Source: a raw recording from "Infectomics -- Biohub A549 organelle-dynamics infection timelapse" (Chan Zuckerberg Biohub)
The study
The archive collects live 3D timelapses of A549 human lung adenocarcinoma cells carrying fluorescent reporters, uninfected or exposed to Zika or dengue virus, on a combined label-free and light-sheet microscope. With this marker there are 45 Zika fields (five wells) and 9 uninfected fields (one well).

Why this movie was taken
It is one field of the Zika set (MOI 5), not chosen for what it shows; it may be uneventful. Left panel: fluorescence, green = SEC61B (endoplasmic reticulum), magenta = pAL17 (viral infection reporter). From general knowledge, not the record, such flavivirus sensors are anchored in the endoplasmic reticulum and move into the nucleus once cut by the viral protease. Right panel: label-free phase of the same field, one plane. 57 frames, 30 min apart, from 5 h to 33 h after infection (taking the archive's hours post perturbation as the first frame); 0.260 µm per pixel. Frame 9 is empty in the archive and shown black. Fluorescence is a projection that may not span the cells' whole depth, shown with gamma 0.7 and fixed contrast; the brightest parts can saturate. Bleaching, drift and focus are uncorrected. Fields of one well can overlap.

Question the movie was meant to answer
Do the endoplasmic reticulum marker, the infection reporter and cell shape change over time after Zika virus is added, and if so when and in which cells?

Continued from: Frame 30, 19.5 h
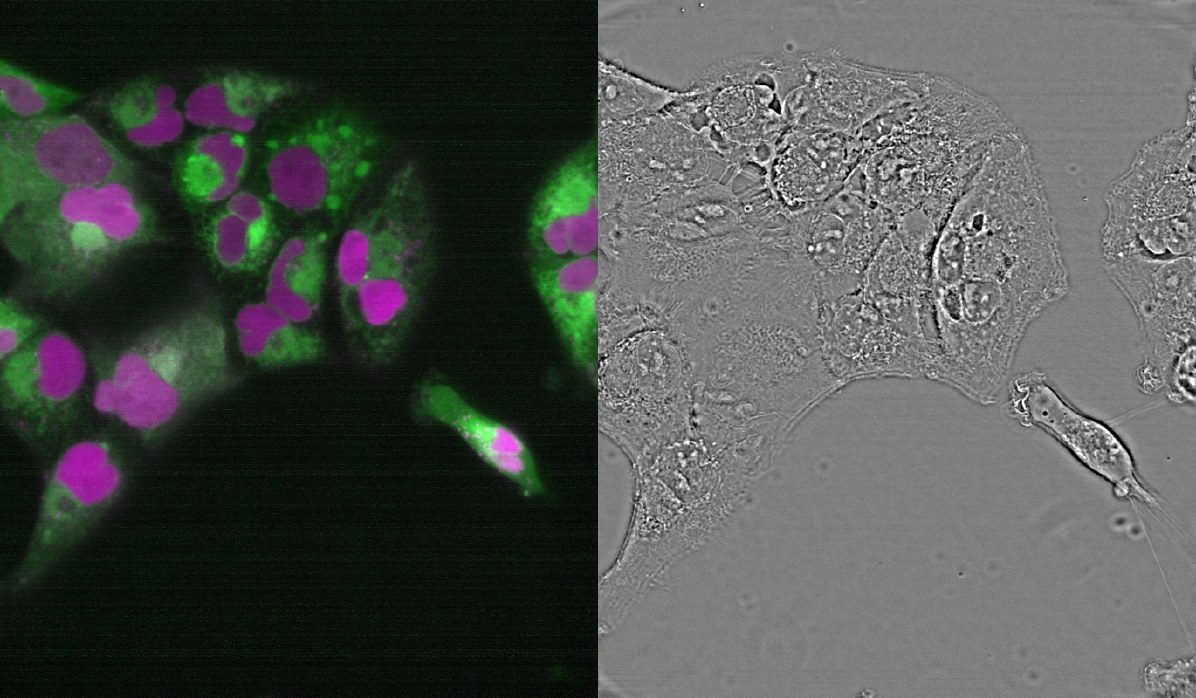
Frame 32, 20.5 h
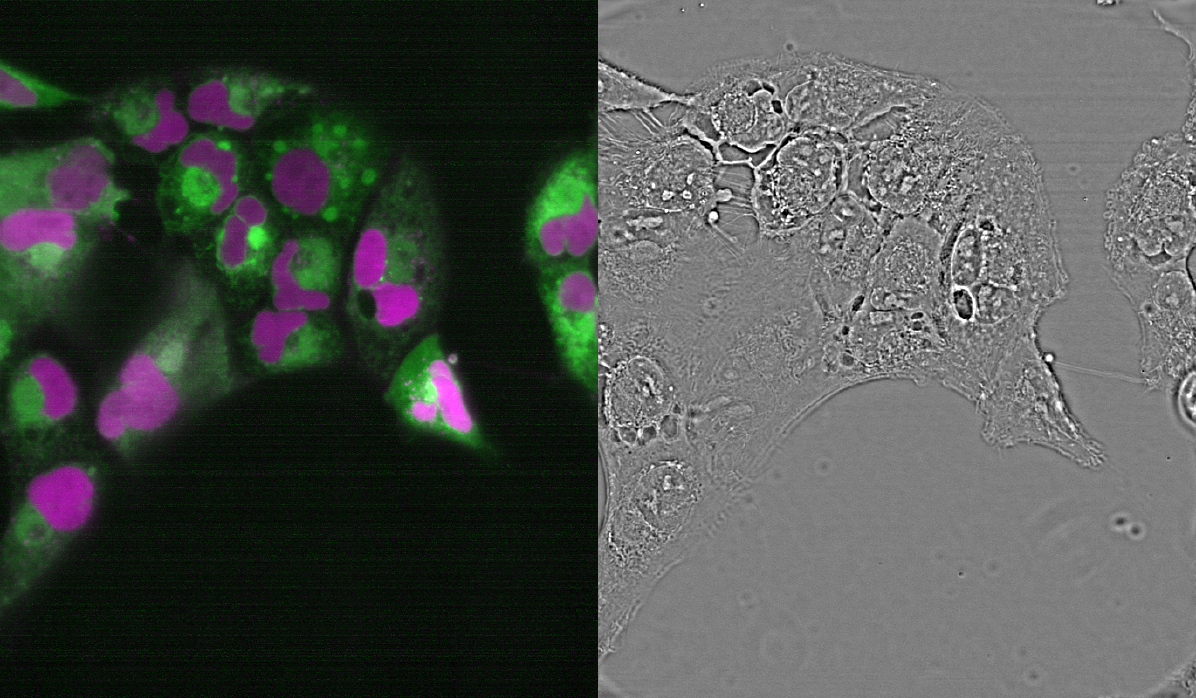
The spindle cell joins the island: it shortens and contacts the lower corner by 20 h, then flattens into a triangle by 20.5 h, still holding a fine strand across the gap. Its lobed nucleus has the strongest pAL17 here, consistent with advanced reporter cleavage, yet it still migrates and spreads; part of its brightness before flattening may reflect thickness.

Elsewhere, the large inner cells pull back from the crowded upper group, opening a gap crossed by taut strands, probably because contraction has outpulled their junctions. Nuclear pAL17 shows no clear new rise, and the pale inner neighbour stays weak. In the strong SEC61B daughter with a divided nucleus, ER condenses into a brighter compact body, while a neighbouring nucleus bends further around its ER mass.

The large vacuole excluding both markers grows and dents the outer-edge cell's lower nucleus, and smaller ones appear in the lower inner cells. Vacuolation is thus becoming more widespread, although macropinocytosis remains possible.

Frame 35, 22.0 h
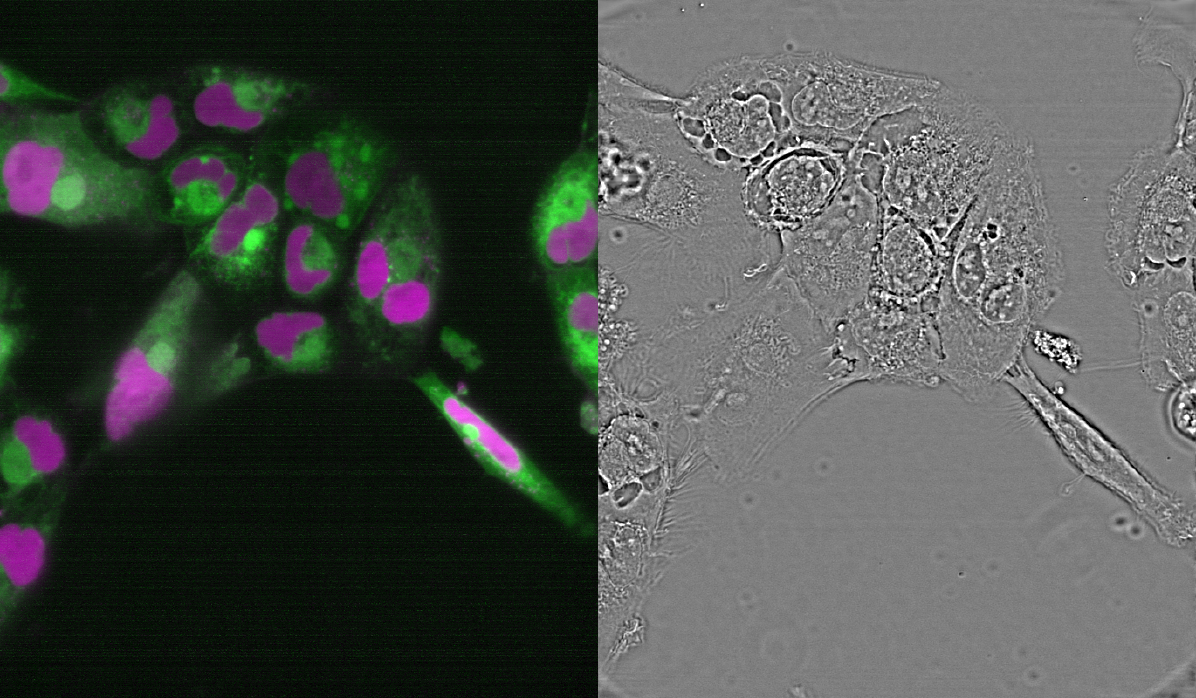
The infected field is losing cohesion: cells contract, lengthen and pull apart, without a general rise in nuclear pAL17. The spindle cell stretches outward again but stays tied to the island's corner, its bright nucleus drawn out with it. The lower inner cells retreat, leaving retraction fibres. In the cell at the concave edge, ER withdraws toward the nucleus, although phase still shows a thin sheet, so an ER patch is stranded near the margin. Its nucleus brightens only because it shrinks; the total pAL17 it holds hardly changes.

The pale inner neighbour changes fastest. By 21 h it pulls back, its SEC61B is in globules and its nucleus is no longer recognisable, while phase shows a granular, blebbed mass. It may be dying, but partly leaves view. A SEC61B-bearing fragment drifting in from 21 h is probably debris from an unseen dead cell.

One strong SEC61B daughter rounds up but keeps a lobed, pAL17-filled nucleus, so it has not entered open mitosis. Nearby, a nucleus curls tightly around its shrinking ER mass. The large outer-edge vacuole collapses as vacuoles accumulate around an upper cell: individual vacuoles are transient even as vacuolation persists.

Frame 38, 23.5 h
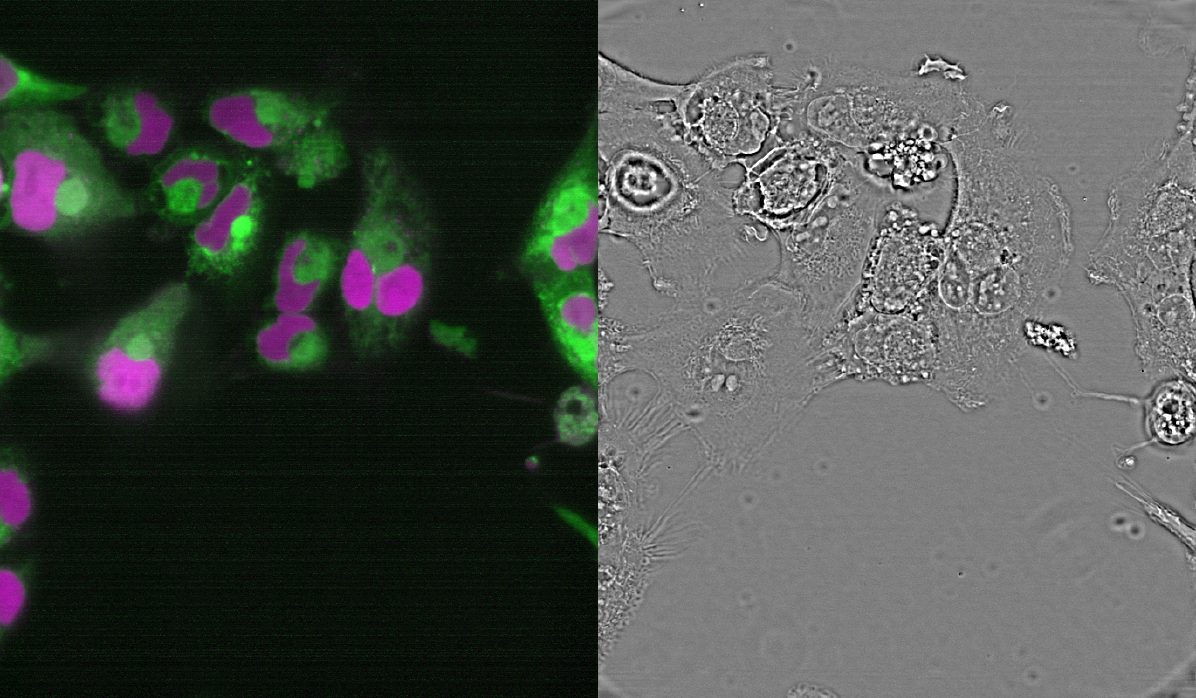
One reporter-positive cell dies, apparently by apoptosis or a similar blebbing death. The upper cell with SEC61B globules still has a rounded nucleus at 22.5 h, although it is already contracting. By 23 h it has broken into blebs and its recognisable nucleus is gone, with only faint pAL17 in a few blebs. By 23.5 h it is a compact remnant. The pale inner neighbour, globule-bearing before it blebbed, is now a rounded, refractile body lying over the bright inner cell, so it has probably died too. Scattered ER globules thus preceded both deaths; they could be small replication compartments that never merged, or failing ER. Neither cell was among the brightest for nuclear pAL17, and the upper cell's had been fading for hours, so reporter brightness does not predict death here; virus and other stress remain possible causes.

The death leaves a gap bordered by the outer-edge cell's taut margin; that cell stays spread with bright nuclei. The neighbour with the curved nucleus steepens, gains a blistered outline and presses against the cell below, perhaps under early stress. The spindle cell breaks its tie to the island and migrates out of view, while a rounded, vacuolated cell without a clear pAL17 nucleus, possibly dying, appears across the gap.

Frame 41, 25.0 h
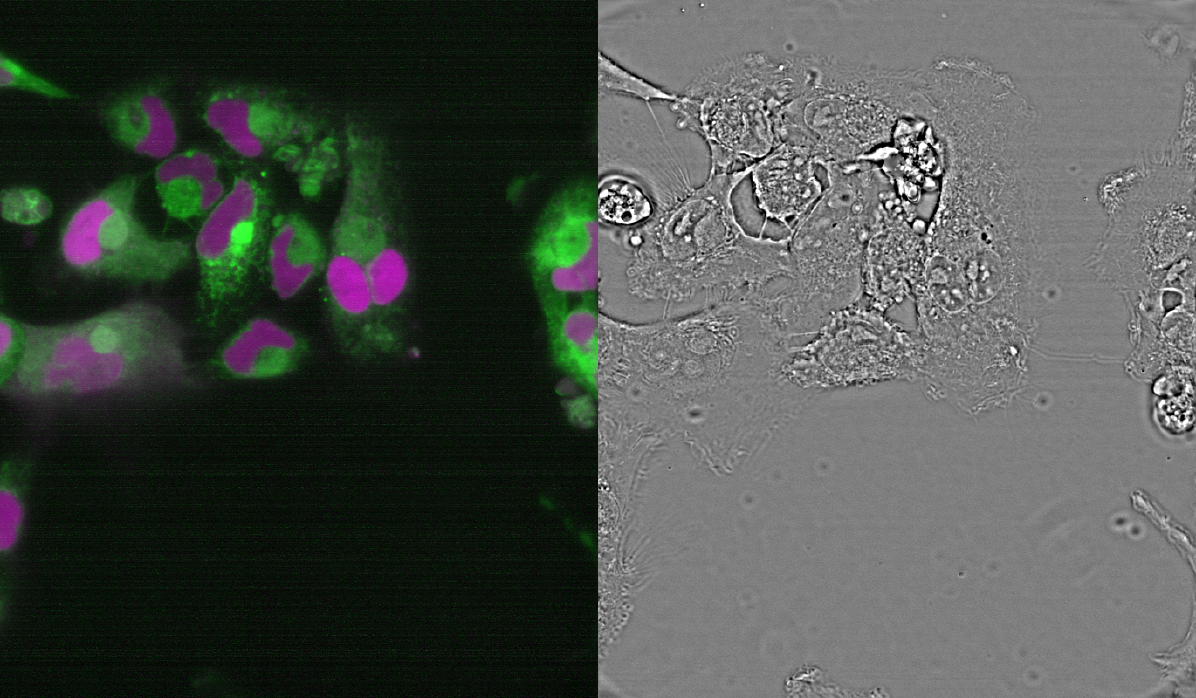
The large cell at the concave edge abruptly loses nuclear confinement of pAL17. Its nucleus stays bright through 24.5 h, but by 25 h it has lost about half its signal, though still lobed, while weak pAL17 spreads through the cytoplasm. The cell remains flat with its round ER mass intact, unlike the rounded mitotic cells seen earlier. The nuclear envelope has probably ruptured or lost its barrier, releasing soluble cleaved reporter; very early mitosis or the onset of death remains possible, and reversed infection would be a poor explanation.

Its bright neighbour contracts as a gap opens between them, its nucleus curving more tightly around a similar ER mass. As it moves, it uncovers the pale cell's compact remnant, which keeps SEC61B but no nuclear pAL17. The strong SEC61B daughter still pulls on taut strands without dividing. The two daughters of the cell that divided at 16 to 17 h also separate, whereas the outer-edge cell extends a broad lamella with bright nuclei, so reporter cleavage still does not preclude spreading.

The apoptotic remnant persists, and the vacuolated cell across the gap becomes more blebbed without nuclear pAL17, strengthening the view that it is dying.

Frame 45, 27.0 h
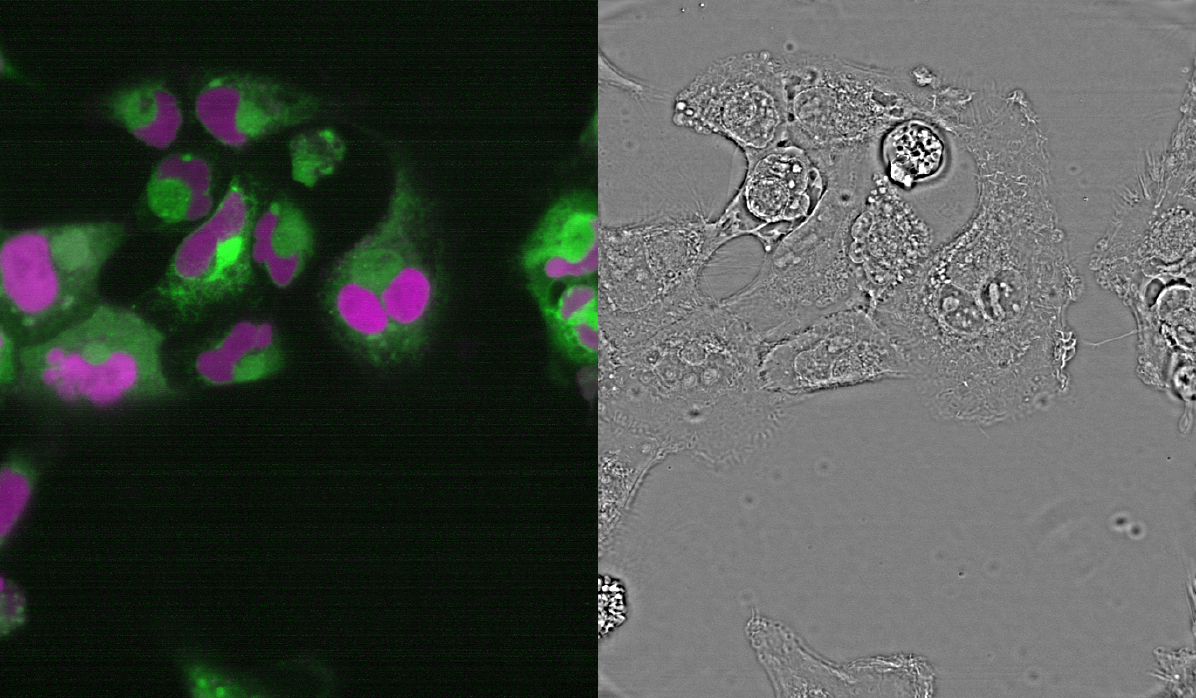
The concave-edge cell regains its nuclear barrier, so its pAL17 loss at 25 h was most likely a transient envelope rupture rather than the onset of death. By 25.5 h cytoplasmic pAL17 has fallen and the nucleus again holds about as much reporter as before, suggesting rapid re-import of the cleaved fragment. In other cells, ESCRT machinery reseals interphase ruptures caused by cytoskeletal compression (PMC8657813). Small pAL17-filled buds project from the nucleus at 25.5 h and look separate by 26.5 h, perhaps herniations or micronuclei from a weakened envelope; failed mitosis seems less likely because the cell never rounded.

In this cell and its bright neighbour, the round ER mass persists, about 8 µm across in the neighbour at 25 h, though its contrast with the surrounding SEC61B softens as the cells spread. The neighbour's curved nucleus fills out as the cell flattens, so nuclear bending partly follows cell shape. Several smaller cells still keep dense ER against indented nuclei, and one more nucleus becomes lobed.

The outer-edge pair pulls away from the rounded apoptotic remnant, its rear thinning to a tail as a ruffling lamella advances. At the lower inner margin a weakly reporter-positive cell rounds by 26 h, blebs and is a compact granular body by 27 h, probably dying.

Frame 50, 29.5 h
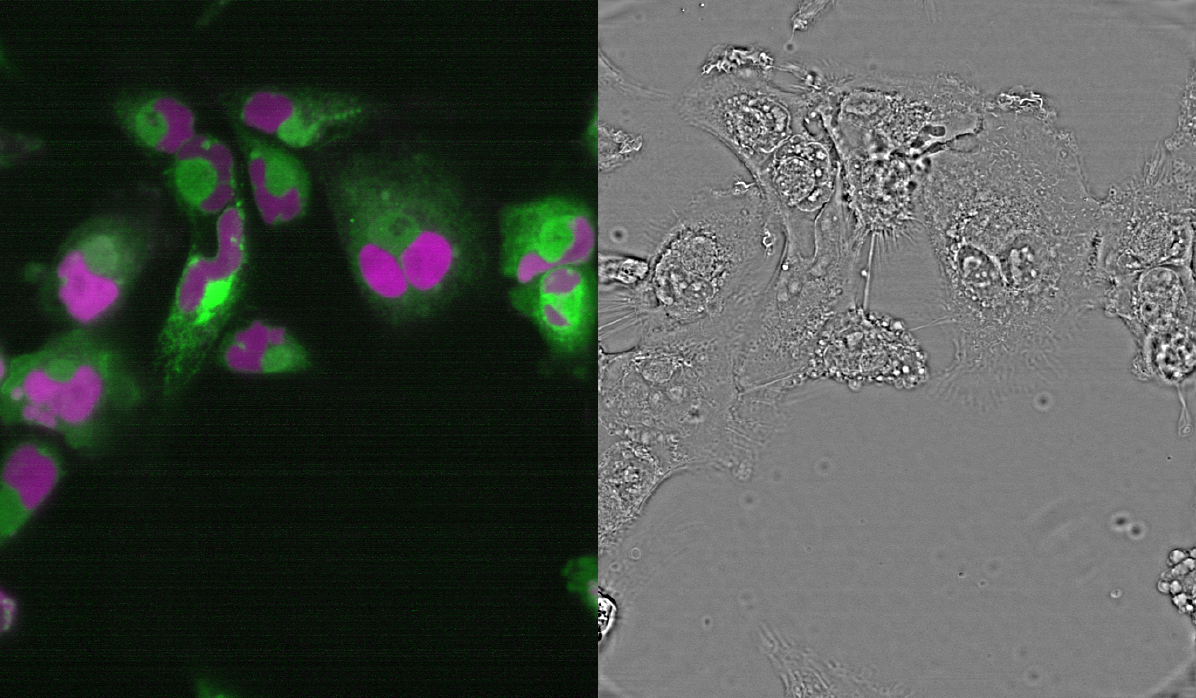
Mechanical strain now dominates the surviving cells, with no general new rise in nuclear pAL17. The bright concave-edge neighbour still spreads a ruffled margin at 29 h, then contracts within 30 minutes, leaving retraction fibres; its nucleus crumples but keeps its pAL17, and its dense, rounded ER body persists throughout. The strong SEC61B cell elongates beside its neighbour, and its nucleus narrows and bends into an S by 29.5 h without visible reporter leakage, so its envelope probably holds. The budded nucleus beside them stays bright and irregular.

The apoptotic remnant breaks into granules at 27.5 h and loses recognisable SEC61B by about 28.5 h, probably through membrane rupture and protein loss; debris stays on or within neighbours, so uptake is possible. The adjacent blistered cell smooths at 28.5 h, showing that this stress can reverse, whereas the small lower cell becomes blistered as its contacts thin to strands. The outer-edge pair retracts its tail and reaches the cells across the gap, still motile despite strong reporter.

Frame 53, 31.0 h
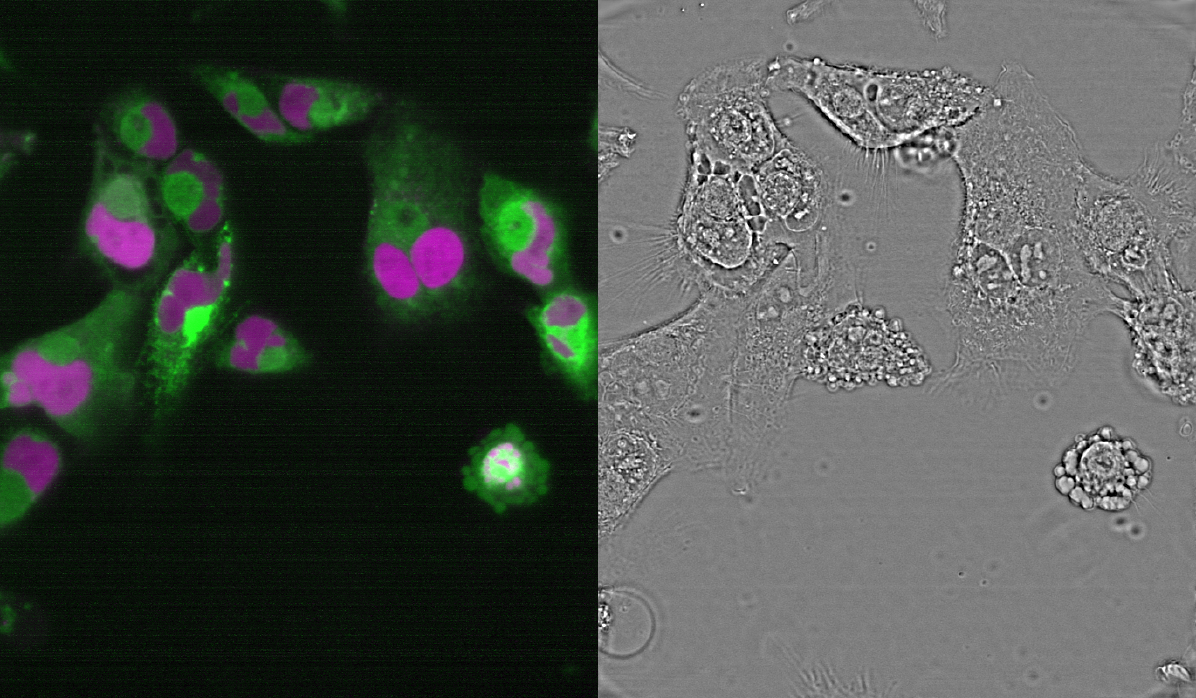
A strongly reporter-positive cell is now severely stressed. It arrives from across the gap, rounded and ringed by SEC61B-containing blebs, and its pAL17 is broken into central patches around and over dense ER. Open mitosis would disperse the reporter, so a lobed or fragmented nucleus squeezed inside a contracting cell fits better; by 31 h the core is tighter, but whether this is death cannot yet be told. Its strong pAL17 and dense ER recall the spindle cell that left on this side at about 23.5 h, and it may be the same cell.

At the lower inner margin, the granular body left by the cell that rounded at 26 h inflates a smooth balloon at 30.5 h. Weak pAL17 first fills the balloon and is almost gone by 31 h, probably late membrane failure of an already dead cell, although it lies partly out of view.

Survivors continue to pull apart. The small blistered cell loses its strand to the upper cells by 30 h but keeps a lobed, reporter-filled nucleus. The concave-edge neighbour draws up against two smaller cells, and its crumpled nucleus smooths by 31 h without leakage, so that deformation was reversible. SEC61B-poor vacuoles or intercellular spaces open along their contact. The outer-edge pair stays bright as its cell narrows.

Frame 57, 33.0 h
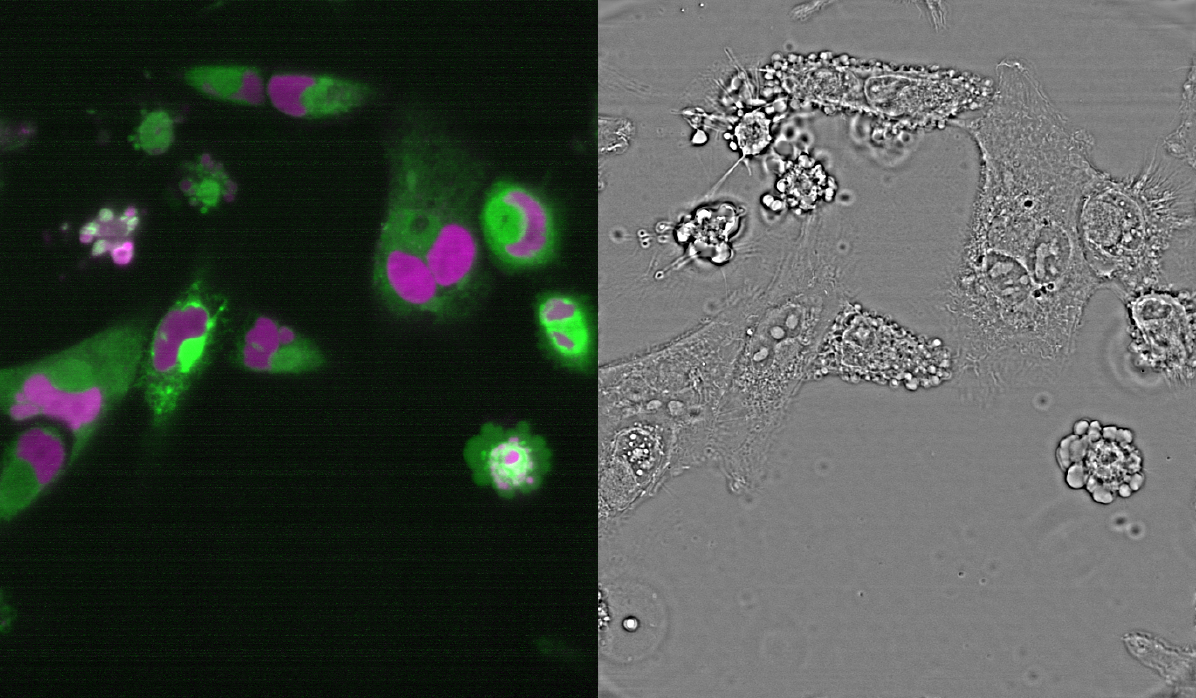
Death now runs through a cluster of three reporter-positive cells, probably by apoptosis. The bright concave-edge neighbour goes first: by 31.5 h it is violently blebbing and its nuclear pAL17 has collapsed into a small body. The upper small cell swells a smooth blister at 32 h and is a blebbed remnant by 32.5 h. The lower one shrinks with its nucleus still curved around its ER at 32.5 h, then fragments by 33 h. All three had compact ER masses; similar infection timing could explain the sequence, as could stress passed between neighbours.

The rounded cell across the gap respreads with ruffles by 31.5 h, then rounds and blebs again by 33 h. Its pAL17 patches persist while it spreads, suggesting a fragmented nucleus in a cell undergoing reversible contractions rather than completed death.

The outer-edge pair stays spread and bright, while the upper cells blister but keep nuclear pAL17. Reporter entry thus preceded these deaths by hours without setting their timing. In A549 cells with a similar Zika sensor, over half died within 16 h of reporter entry (PMC5850402). Two uninfected fields here spread and fill in with dim nuclei and no such cluster of deaths, which supports Zika as the cause, though both come from one well.

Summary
Zika RNA is known to be translated at the ER, where the viral protease would cut the ER-anchored pAL17 sensor and free its fluorescent part to enter the nucleus. At 5 h these A549 cells formed a cohesive, motile island with reticular SEC61B and mostly extranuclear pAL17. Nuclear pAL17 rose in several cells by 8.5 to 9.5 h and was strong in many by 13 h; it rose later in two large inner cells, from about 14 and 16.5 h. Three cells in the island still divided between 11 and 17 h, and their daughters' nuclei regained reporter. ER gathered against indented nuclei in the first cells by about 11 h and in most by 19.5 h, probably as viral remodelling. From about 20.5 h cells contracted and the island lost cohesion. Blebbing deaths began at about 21 to 23.5 h, and three reporter-positive neighbours collapsed between 31.5 and 33 h. The outer-edge pair stayed spread with bright nuclei throughout.

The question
Largely yes. All three features change, in a rough order: nuclear pAL17 by 8.5 to 9.5 h (compare 5 and 13 h), compact ER from about 11 h and widely by 15.5 to 19.5 h (25 h), then contraction and death from about 21 h (33 h). Cells differ: the outer-edge pair responded early with only a faint ER mass, two large inner cells responded hours later, and their pale neighbour became a blebbed mass without a clear rise. Two uninfected fields show dim nuclei, spread ER and growing cover instead, while a second Zika well shows bright nuclei, compact ER and rounded remnants, so the changes go with infection. Fading of cytoplasmic puncta does not, because it occurs in uninfected cells too. The controls come from one well and there is no viral stain. Bleaching, thickness and cells crossing the field limit intensity comparisons, and 9 and 19 h give no fluorescence.

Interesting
First, the concave-edge cell lost about half its nuclear pAL17 by 25 h and regained it by 25.5 h without rounding, then showed nuclear buds. This is probably envelope rupture and repair (fairly confident); strain, ER crowding or viral protease could weaken the envelope. An independent nuclear-import reporter with BAF or ESCRT-III markers, in infected and control cells, would test it.

Second, nuclei curl around dense, rounded ER masses, which persist for hours. Zika is known to concentrate ER into perinuclear masses rich in viral proteins and double-stranded RNA (PMC10754076), so these may be replication compartments pressing on the nucleus (moderately confident), or Golgi and centrosome crowding; one ring of ER was already there by 8.5 h. Double-stranded RNA, NS3 and Golgi staining, with correlative electron microscopy, would separate these.

Third, reporter brightness did not predict death: weaker cells died first, the bright outer-edge pair survived, and three neighbours died within about 90 minutes. Local stress signals or shared infection timing could explain this (low confidence, one cluster). Earlier work with a similar sensor argues against a spreading signal, since cells without nuclear reporter seldom died (PMC5850402). Tracking all fields against controls, with caspase reporters and inhibitors, would test it.

